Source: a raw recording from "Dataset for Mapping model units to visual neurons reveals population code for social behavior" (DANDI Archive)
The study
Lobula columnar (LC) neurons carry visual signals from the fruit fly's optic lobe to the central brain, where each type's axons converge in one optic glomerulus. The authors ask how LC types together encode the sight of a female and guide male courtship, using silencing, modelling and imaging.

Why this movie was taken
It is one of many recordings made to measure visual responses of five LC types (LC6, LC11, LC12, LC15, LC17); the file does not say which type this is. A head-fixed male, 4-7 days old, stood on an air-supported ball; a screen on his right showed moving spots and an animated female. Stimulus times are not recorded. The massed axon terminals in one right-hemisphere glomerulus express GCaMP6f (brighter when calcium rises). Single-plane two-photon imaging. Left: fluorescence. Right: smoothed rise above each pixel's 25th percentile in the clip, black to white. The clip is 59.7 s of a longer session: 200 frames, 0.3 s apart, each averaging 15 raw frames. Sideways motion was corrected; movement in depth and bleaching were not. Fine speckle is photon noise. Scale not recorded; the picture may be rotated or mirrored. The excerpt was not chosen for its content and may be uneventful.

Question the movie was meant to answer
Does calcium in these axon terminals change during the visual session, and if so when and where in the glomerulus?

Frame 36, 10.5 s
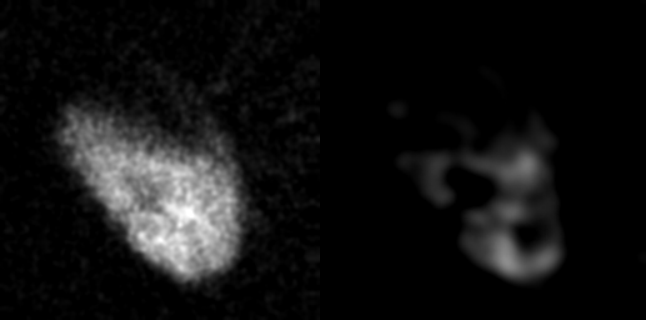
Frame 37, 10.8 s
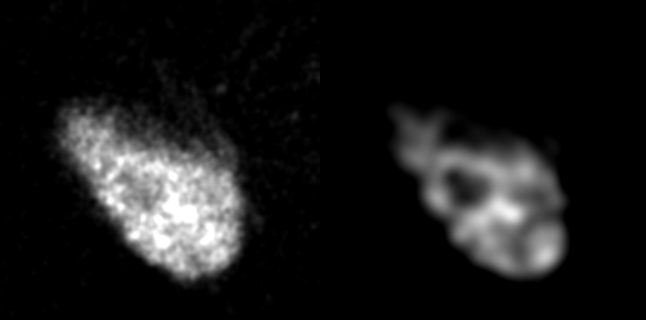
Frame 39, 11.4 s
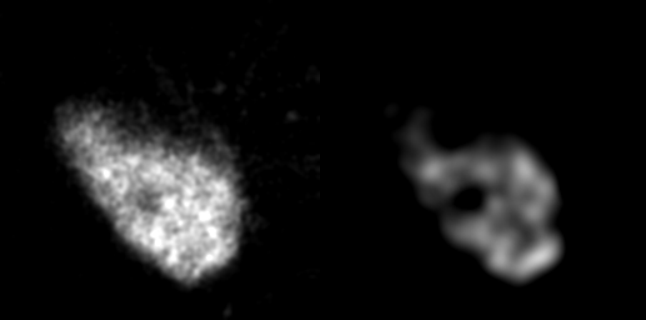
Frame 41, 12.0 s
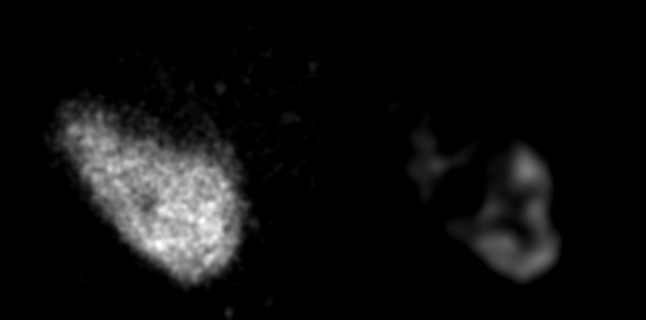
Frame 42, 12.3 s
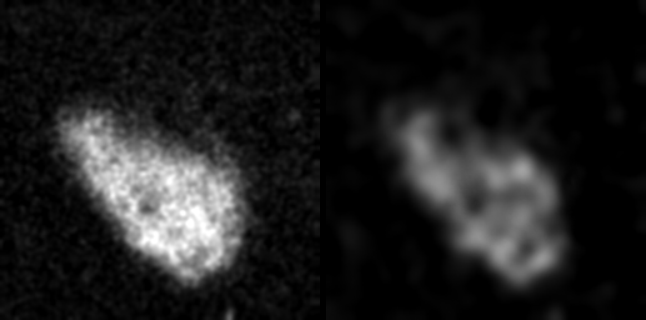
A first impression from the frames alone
Background light falls gradually and returns in one step during both large rises, but its timing relative to the terminals differs. Seen: the background sinks from about 10.2 to 12.0 s and from about 22.8 to 24.0 s, each time returning within one 0.3 s frame. At 12.0 s the terminals are down to about 20% above rest while the background is still at its floor, so the two do not follow the same course. The first fall starts with or just before the rise; in the second the tapered end is already brightening at 22.5 s, when the fall has hardly begun. Inference: a ramp with an abrupt reset resembles stray light from a screen on which a dark object grows and is then removed, making it an accidental stimulus record. The early start of the second rise means darkness alone may not have triggered it; a small object, a position-dependent onset or the fly's own movement could have.

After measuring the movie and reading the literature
Screen light leaking into the microscope reveals stimulus times
The dark background dips around the fly's two large calcium responses are a real loss of light, most likely glow from the stimulus screen while a large dark object is shown for about two seconds, so the movie carries an accidental record of when large stimuli appeared.

The fly's visual terminals brighten strongly twice in this clip, and each time the empty background darkens. The first reader suggested accidental screen light. The pixels support that, although the direct tests, a stimulus log or a laser-off recording, cannot be run here.

The background is flat except for 12 of 200 frames, in two runs. The first fall takes about 0.9 s, holds, and returns in one 0.3 s frame. The second is roughly a third as deep and about 80% restored in one frame. The drop is spatially uniform. Clipping makes the first event's depth uncertain, but not its timing; averaging 15 raw frames limits timing to 0.3 s.

Noise shows whether light or electronics changed. I shifted quiet frames down by the same amount and re-clipped them. Real dip frames were less noisy in 39 of 39 usable frames from five movies, as expected if photons are lost. An apparently exact match to the photon gain did not survive this control: the corrected slopes, 2.6-3.8, exceed the gain, 1.8-2.4. The direction is therefore shown, the quantity not.

Sharp dips occur in 4 of 5 other movies, 14 events in all with this one. Terminals rise significantly in 7 of 13 testable dips, so terminal activity does not create them. Eight of nine reset intervals are close to multiples of 6 s. The paper's stated cycle of 2.4 s fits only four, and other terminal responses do not significantly follow the 6 s rhythm. Both facts count against a simple reading of the schedule.

The Methods supply a plausible source: a projector filtered at 468 nm, green detection at 485-555 nm, and black discs that expand on grey and hold their final size. Stimulus light in two-photon images is a known problem; PMC7515906 is the nearest paper opened. The leak is not mentioned in the source passages read. That the screen is the source, and which disc was shown, are inferences.

Two consequences follow. The leak adds to every pixel, so uncorrected signals are understated during large dark stimuli; at 12.0 s the terminals are about 15% above their pre-event level, and much of the jump at 12.3 s is returning light. The timing mismatch needs no special cause: a small growing disc has moving edges before it blocks much light, which could explain the early start of event 2, and terminals can decay while a static disc remains. This is inference from two events.

A further rise when the object vanishes is significant in only 1 of 14 events, no more than chance, so I do not claim it.

The observation is confirmed and the stray-light interpretation supported. It is an instrumental artefact, useful for dating stimuli and correcting signals.

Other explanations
Detector baseline sag or undershoot (about 3%): predicts unchanged noise and dips tied to bright terminals; noise falls in 39 of 39 usable frames and 6 of 13 dips lack a significant terminal rise. The mismatch between noise slope and photon gain leaves a little room.
Projection, averaging, registration, normalisation or excerpting (about 1%): the movie is a single plane with one constant subtracted and one fixed contrast; rigid shifts cannot darken empty areas uniformly, and edges (mirrored) were excluded. Averaging 15 raw frames does blur onset and reset to 0.3 s, and clipping hides event 1's depth.
Depth motion or laser power drop (about 1%): terminals, and in event 2 a fibre, brighten while empty background falls uniformly.
Fly or ball blocking screen light (about 2%): does not predict near-regular 2 s dips in 5 animals.
General darkening rather than expansion as the trigger for terminals: not excluded; LC6 responds moderately to luminance-matched darkening (PMC5293491), and this LC type is unnamed.

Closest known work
Nearest: PMC7515906 (opened by keyword): says that stimulus light inside the detection range produces an artefact in the two-photon image in Drosophila, and filters against it. Same mechanism; in the passages read it does not recover stimulus timing from the leak. Left as new: only that this dataset's movies carry the leak and that it marks likely stimulus times.
PMC9041195 (opened by keyword): stimulus-light crosstalk in two-photon imaging, solved by time interleaving. Same mechanism, other preparations.
PMC5293491 (opened by keyword): filters reduce display emission overlapping GCaMP; LC6 and LC16 respond to dark loom and less to luminance-matched darkening. Leak not analysed in the passages read.
PMC7744102 (opened by keyword): LC6 responds to dark looming and darkening but not to receding dark or bright looming discs.

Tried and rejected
Quantitative match of background noise slope to photon gain: seemed good in a check, withdrawn after the offset-only control showed bias from clipping. Removal response: 1 of 14 events, not above chance. The paper's 2.4 s cycle: 4 of 9 intervals. Phase-locking of other terminal responses to the 6 s grid: no support. Assigning dips to named stimuli by disc-area fits: not discriminating, several R2 0.94-0.997. A common dark level across movies: floors differ. Searches for stray light used as a stimulus marker found nothing specific.

